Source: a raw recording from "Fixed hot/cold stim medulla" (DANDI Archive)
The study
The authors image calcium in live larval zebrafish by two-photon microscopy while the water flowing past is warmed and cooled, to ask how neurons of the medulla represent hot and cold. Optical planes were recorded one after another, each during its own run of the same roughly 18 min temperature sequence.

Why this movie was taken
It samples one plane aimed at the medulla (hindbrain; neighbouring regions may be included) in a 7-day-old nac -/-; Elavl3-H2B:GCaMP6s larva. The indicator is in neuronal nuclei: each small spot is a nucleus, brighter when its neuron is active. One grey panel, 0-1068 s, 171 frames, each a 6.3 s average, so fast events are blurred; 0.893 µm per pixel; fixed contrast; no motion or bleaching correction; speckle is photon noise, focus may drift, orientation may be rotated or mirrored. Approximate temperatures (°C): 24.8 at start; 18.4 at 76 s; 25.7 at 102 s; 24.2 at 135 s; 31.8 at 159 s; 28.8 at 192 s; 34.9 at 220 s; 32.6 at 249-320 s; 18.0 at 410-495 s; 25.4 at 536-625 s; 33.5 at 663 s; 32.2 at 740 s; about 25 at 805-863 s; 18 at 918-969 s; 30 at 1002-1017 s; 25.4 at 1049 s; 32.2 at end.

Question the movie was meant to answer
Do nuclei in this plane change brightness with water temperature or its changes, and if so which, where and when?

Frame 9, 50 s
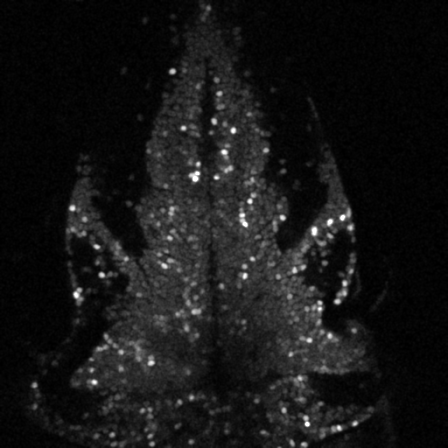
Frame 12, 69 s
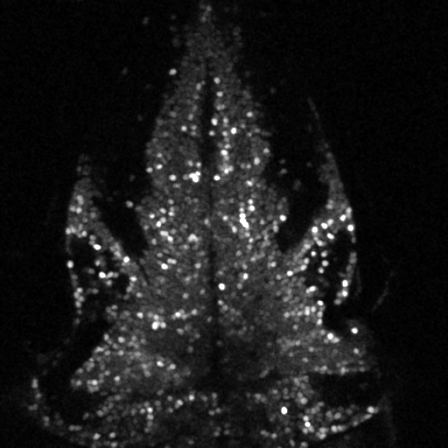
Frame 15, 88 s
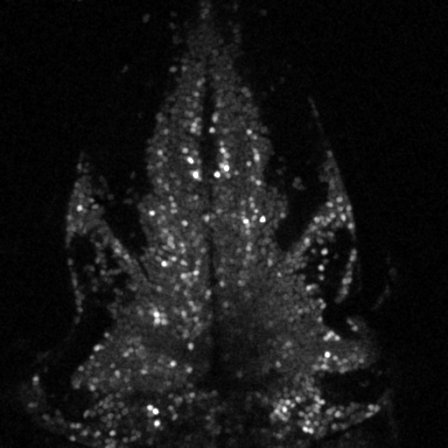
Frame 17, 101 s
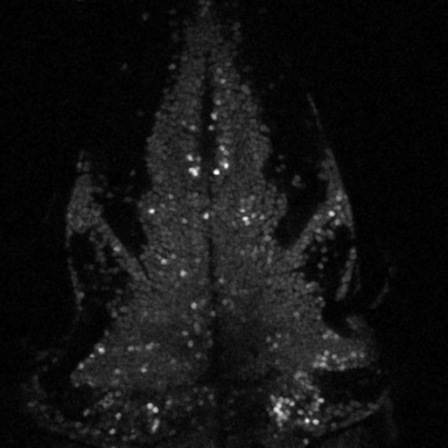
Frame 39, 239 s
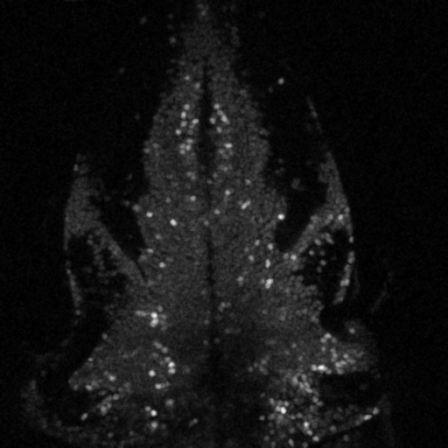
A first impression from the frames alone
The same few flanking-strip neurons lead the cooling response, lighting before the medulla. Seen: three nuclei in what looks like the same row are bright at 25 s, around the start of steep cooling, when the medulla is little changed, and strengthen by 50-57 s. The same row is among the brightest structures at 880 s, when most medullary neurons are still dim, and is bright at 364 s with water near 26 °C. Established: cold-sensing afferents of the head have somata in cranial ganglia. Inference: these could be the most sensitive cooling detectors in the plane, perhaps primary afferents, with the medulla downstream. The notes treat the islands as one early group; recurrence of a few particular cells at the front of the sequence is new.

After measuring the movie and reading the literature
Three brain-edge neurons lead two large coolings
In one imaged slice of one baby zebrafish, the same three neighbouring nerve cells at the edge of the hindbrain switched on about 45 seconds before the typical responding cell in both large coolings that could be timed, one starting from 32.6 °C and one from 25 °C.

What could not be tested comes first: who drives whom, what these cells are, whether flow or movement contributes, and whether other fish have them. What is seen is an order of recruitment in one plane of one fish.

Most neurons that brighten on cooling do so well into the fall. Three neighbouring nuclei in the inner arm of the right-hand strip do not. As water falls from 32.6 °C they go from dim to near the display ceiling almost in one 6.3 s frame at about 339 s, near 30 °C. The medullary average reaches half its rise about ten frames later, the strip average about six. At the next cooling timed, from 25 °C, they rise at 861-867 s and the typical cell about 45 s later. Of 186 nuclei with sustained rises in both coolings they are the only three early in both, and stay in front with fixed thresholds.

The first reader's observation stands for two of two timed coolings, with limits. The 25 s frame shows no lead, because the triplet and several medullary nuclei are already bright. One frame after the cut a medullary cell joins them, and in plane 10 a medullary cell is as early as they are. The cut was set after seeing the cells, and spontaneous activity gives 16 spurious onsets in a steady hold.

Could the data handling have produced this? Frame averaging limits timing to 6.3 s but cannot create a 45 s lead. Clipping was checked. Focus moves with temperature, but the nuclei are seen dim just before lighting, and frames with equally matched structure show them dim and bright. In plane 10 the same row is bright at the first frame, when focus coincides, and dim at 32.6 °C. This confirms the cells, not their lead.

The onsets near 30 and 25 °C exclude one fixed absolute temperature, so sensitivity to a fall relative to recent temperature is the natural reading. It is incomplete: a seven-degree fall at 740-805 s gave the triplet 24-30% of its amplitude. The whole plane was weak then (median 10%), so this says little about these cells in particular and leaves rate, history or a flow cue open.

Primary afferents driving the medulla is not supported: the strip looks continuous with the hindbrain around a neuropil-like gap, though no marker proves it.

The record contains no results and the source paper was not found. The nearest paper opened (PMC12151342) concerns behaviour and models. Change-sensitive thermosensory neurons are a known kind (fly, abstract only).

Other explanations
1. Primary cold afferents in a cranial ganglion driving the medulla (first reader), about 10%. For: among the earliest cells. Against: strip looks continuous with hindbrain; equally early medullary cell in plane 10. Needed tests (ganglion marker, ablation, faster imaging) cannot be run here.

2. Another event tied to strong cooling, such as flow or valve switching, or movement/arousal, about 22%. For: abrupt joint switch; partial response to the 740-805 s fall across the whole plane; subject id says 'FlowExperiment'. Against: sustained through most of each ramp. Needed flow and tail records are unavailable.

3. Focus movement, about 5%. For: real temperature-linked shifts. Against: same nuclei dim just before, and dim versus bright at matched structure.

4. Tail of an ordinary spread of thresholds or spontaneous coincidence, about 8%. For: post hoc cut-offs, two events, 16 spurious onsets in a steady hold, scattered early cells in planes 10 and 12. Against: three adjacent cells, both times, P=0.0006 on shuffling.

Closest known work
PMC12151342 (opened, passages only): larval zebrafish temperature behaviour, with model inference about previously identified temperature- and motor-tuned neurons. Same: temperature-change processing, Elavl3-H2B:GCaMP6s line. Differs: behaviour and modelling; the passages read report no cooling-onset neurons of the lateral hindbrain. Left as new against it: the recruitment order and the position of the three cells.
PMC10624821 (not opened, abstract): Drosophila second-order neurons give ON responses to temperature change independent of absolute temperature. Same: change rather than absolute temperature. Differs: fly; respond to heating and cooling.
PMC7352406 and PMC5392520 (not opened): mammalian cold-sensitive afferents. Same: cooling-sensitive. Differs: primary afferents, mammals.

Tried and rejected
Focus drift as sole cause: rejected by matched-structure frames. Saturation biasing half-maximum onset: rejected with fixed thresholds. 'Whole strip leads': strip medians only 61 v 63 and 146 v 146 against the rest. Left mirror strip: onsets at frames 56-65 and 141-148, later than the triplet. 'Every large cooling' and 'before all medullary cells': dropped. Rate selectivity from the weak 740-805 s response: dropped, since the whole plane responded weakly. Triplet's lead in planes 10 and 12: focus did not match, no negative claim.

